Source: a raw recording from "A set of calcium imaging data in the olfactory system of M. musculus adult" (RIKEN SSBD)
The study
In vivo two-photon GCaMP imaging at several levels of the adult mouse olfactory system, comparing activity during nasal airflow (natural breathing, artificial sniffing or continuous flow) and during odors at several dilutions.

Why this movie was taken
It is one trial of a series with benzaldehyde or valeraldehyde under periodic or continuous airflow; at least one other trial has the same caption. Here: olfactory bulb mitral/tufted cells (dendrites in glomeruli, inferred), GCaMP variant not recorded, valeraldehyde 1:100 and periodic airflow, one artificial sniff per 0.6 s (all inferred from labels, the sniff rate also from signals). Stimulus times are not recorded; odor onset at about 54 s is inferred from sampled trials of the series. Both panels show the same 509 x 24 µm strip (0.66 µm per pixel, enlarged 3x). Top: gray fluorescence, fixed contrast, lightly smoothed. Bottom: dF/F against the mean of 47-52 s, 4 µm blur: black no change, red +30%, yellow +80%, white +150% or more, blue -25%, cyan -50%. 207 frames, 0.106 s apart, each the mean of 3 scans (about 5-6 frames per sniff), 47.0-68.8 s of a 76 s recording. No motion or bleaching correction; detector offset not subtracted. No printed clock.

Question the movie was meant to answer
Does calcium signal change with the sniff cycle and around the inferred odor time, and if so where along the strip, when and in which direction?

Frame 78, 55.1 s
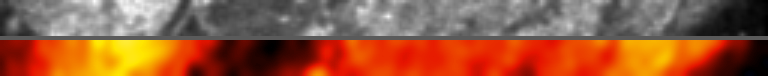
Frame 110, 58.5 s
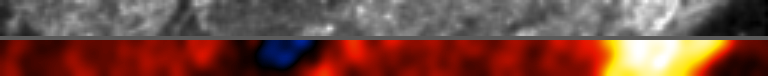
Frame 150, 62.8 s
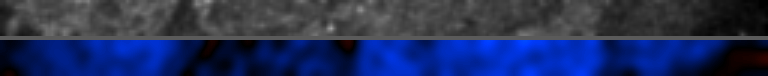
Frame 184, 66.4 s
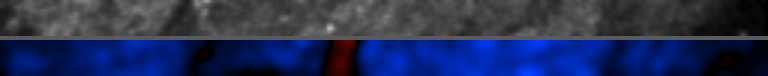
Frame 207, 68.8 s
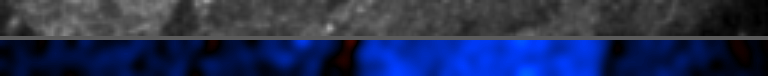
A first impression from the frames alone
The post-odor deficit builds slowly and has a different lifetime in each glomerulus. Seen: in the kymograph the far-left signal crosses its pre-odor mean near 60.9 s, keeps deepening to about 64-65 s, then fades almost completely by 68.8 s. The right neighbour was driven hardest and longest, but it has a shallower deficit that lifts earlier. The main territory's drive had shrunk most during odor, yet it is still about 20-25% low in troughs at the end. Deficit depth and duration therefore do not follow prior excitation from one glomerulus to the next. Inference: a single cause such as bleaching, or calcium-dependent afterhyperpolarisation scaled to activity, fits poorly. Glomerulus-specific recovery of sensory input or local inhibition fits better.

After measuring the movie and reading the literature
Post-odor dips depend on glomerulus and odor
In five recordings from what looks like one mouse, neighbouring relay stations of the olfactory bulb fell below their resting calcium signal on different schedules after an odor, and one station dipped deeply and slowly after both trials of one odor but little or not at all after three trials of another.

What cannot be tested comes first. There is no odor-free trial, no input recording and no inhibition block, so cause is open. The source paper was not found. The data are five trials, apparently one field, and the two odor sets are offset by about 4 µm with a somewhat different image.

Seen: after valeraldehyde, the far-left glomerulus sinks slowly in 2 of 2 trials. It goes from -13% shortly after the odor to -25 to -27% three to five seconds later, with minima at +4.3 and +3.4 s, then recovers. The pre-odor three-sniff SD is about 1%, and removing the pre-odor trend leaves -22 to -23%. The main territory is already at -25% at the start and stays there (2 of 2). In one trial its nominal minimum falls close to far-left's, so early depth separates them better than time of minimum.

Several details of the first reader fail. The right neighbour is as deep as far-left in gray and recovers more slowly; it looked shallow because detector offset compresses dim tissue, and its depth is trend-sensitive. Far-left is still about -13% at the end, and far-left lost the most drive. Within the valeraldehyde trials, deficit did follow response size (Spearman -0.9, -0.8, n=5), so this movie alone does not support the claim.

The benzaldehyde trials do support it, with one reservation. Far-left's mean drive was as large or larger, yet its minimum was -6, -9 and +8% in three trials. Under periodic flow its signal cleared within about 0.6 s, so slow indicator decay is not the reason. Against this, early drive was larger for valeraldehyde, 86-89% against 64-70%, so a peak-based rule survives for far-left alone. It fails for the second territory, which reaches -36% after being suppressed by benzaldehyde in 2 of 2 periodic trials.

So the after-response depends on odor and glomerulus together. Mechanism is inferred only. Valeraldehyde adaptation is my leading guess for far-left, but its fitted plateau during odor is still above baseline and it has little sniff-locked input to lose. Bulbar inhibition is nearly as likely.

Averaging cannot create a descent this slow, though offset scales every depth and the excerpt ends before full recovery. Odor-specific post-odor suppression in mouse mitral/tufted glomeruli is already reported (PMC13066794). What remains is the dip's time course in one glomerulus for two odors.

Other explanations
1. Bleaching, drift, focus or field change (about 5%). For: pre-odor slopes up to -0.9 %/s in some regions; Val and Bz fields differ slightly. Against: FL dips and recovers within 2 of 2 Val trials, detrending leaves -22 to -23%, shifts within movies are sub-pixel.

2. Excitation-scaled afterhyperpolarisation or calcium extrusion as only cause (about 10%). For: Val rank correlations -0.9 and -0.8; larger early FL drive for Val. Against: G2 has its deepest deficit (-36%) after being suppressed, in 2 of 2 periodic Bz trials; right is excited by Bz without an immediate dip, 3 of 3.

3. OSN adaptation with loss of tonic or airflow input (about 40% as main FL cause). For: FL Val response collapses during delivery; main's sniff-locked swing drops from 54 to about 30-34%. Against: FL has little sniff-locked swing to lose (9% before, 7-9% after); fitted within-odor plateau is above baseline. Untested without OSN terminal imaging.

4. Bulbar inhibition with its own kinetics (about 35%). For: G2 suppression during Bz, opposite signs in neighbours. Against: inhibition from the active right glomerulus alone fails, since main stays low when right is low too (Val, 2 of 2). Untested.

5. Lingering valeraldehyde masking an early deficit (about 10%). For: gives a slow descent. Against: right, driven most strongly, is below baseline by the +0.6-1.8 s window in 2 of 2.

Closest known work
Nearest opened: PMC13066794 (iScience 2026), two-photon GCaMP6f imaging of mitral/tufted dendrites in mouse glomeruli. Same: odor-specific post-odor signals lasting seconds, suppression of glomeruli after offset, rebound after suppression, and the argument that sensory adaptation alone is insufficient. What is left as new: the time course of the dip in one glomerulus for two odors, under artificial sniffing, in 5 trials. The periodic benzaldehyde trials also depart from simple inversion, since the suppressed region stays suppressed and the strongly excited one stays excited (2 of 2). Only parts of that paper were read.

PMC8059884 (opened): glutamate and calcium on mitral/tufted dendrites; patterns differ by glomerulus and odor, suppression usually accompanies reduced glutamate. Different: suppression scored from onset to 0.5 s after offset.

PMC4585128 (opened): habituation after 30 s odor attributed to OSN adaptation. Different: later responses, not baseline.

PMC13116878 (opened): glomerulus-specific basal activity partly driven by airflow; no post-odor dip in the passages read.

PMC8127944 (opened): passages returned exclude offset dynamics.

PMC6597857 (abstract only): inhalation-linked dynamics.

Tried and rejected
Rejected or limited: colour-panel depth comparison between glomeruli (offset compresses dim regions). Rank correlations within trials (n=5; -0.9, -0.8 for Val, +0.6 to +0.7 for Bz) are not proof either way; the sign means more response went with a deeper deficit in Val and a shallower one in Bz. Lateral inhibition from right as single cause. Motion and focus within movies. Linear trend: FL result survives, right's depth does not survive equally in Val_62. Earlier statement of identical fields between odors was narrowed after registration. Could processing have made it? Three-scan averaging and a 3-sniff mean smooth over about 1.8 s and cannot create a 3-4 s descent. The baseline choice (47-52 s) shifts levels by a few percent. The strip is a fixed 24 µm excerpt, so out-of-plane tissue is unseen. The clip ends at 68.8 s of 76 s, so full recovery times of main and right are unknown. Unknown offset scales all depths. Searches for post-odor responses found one close paper.

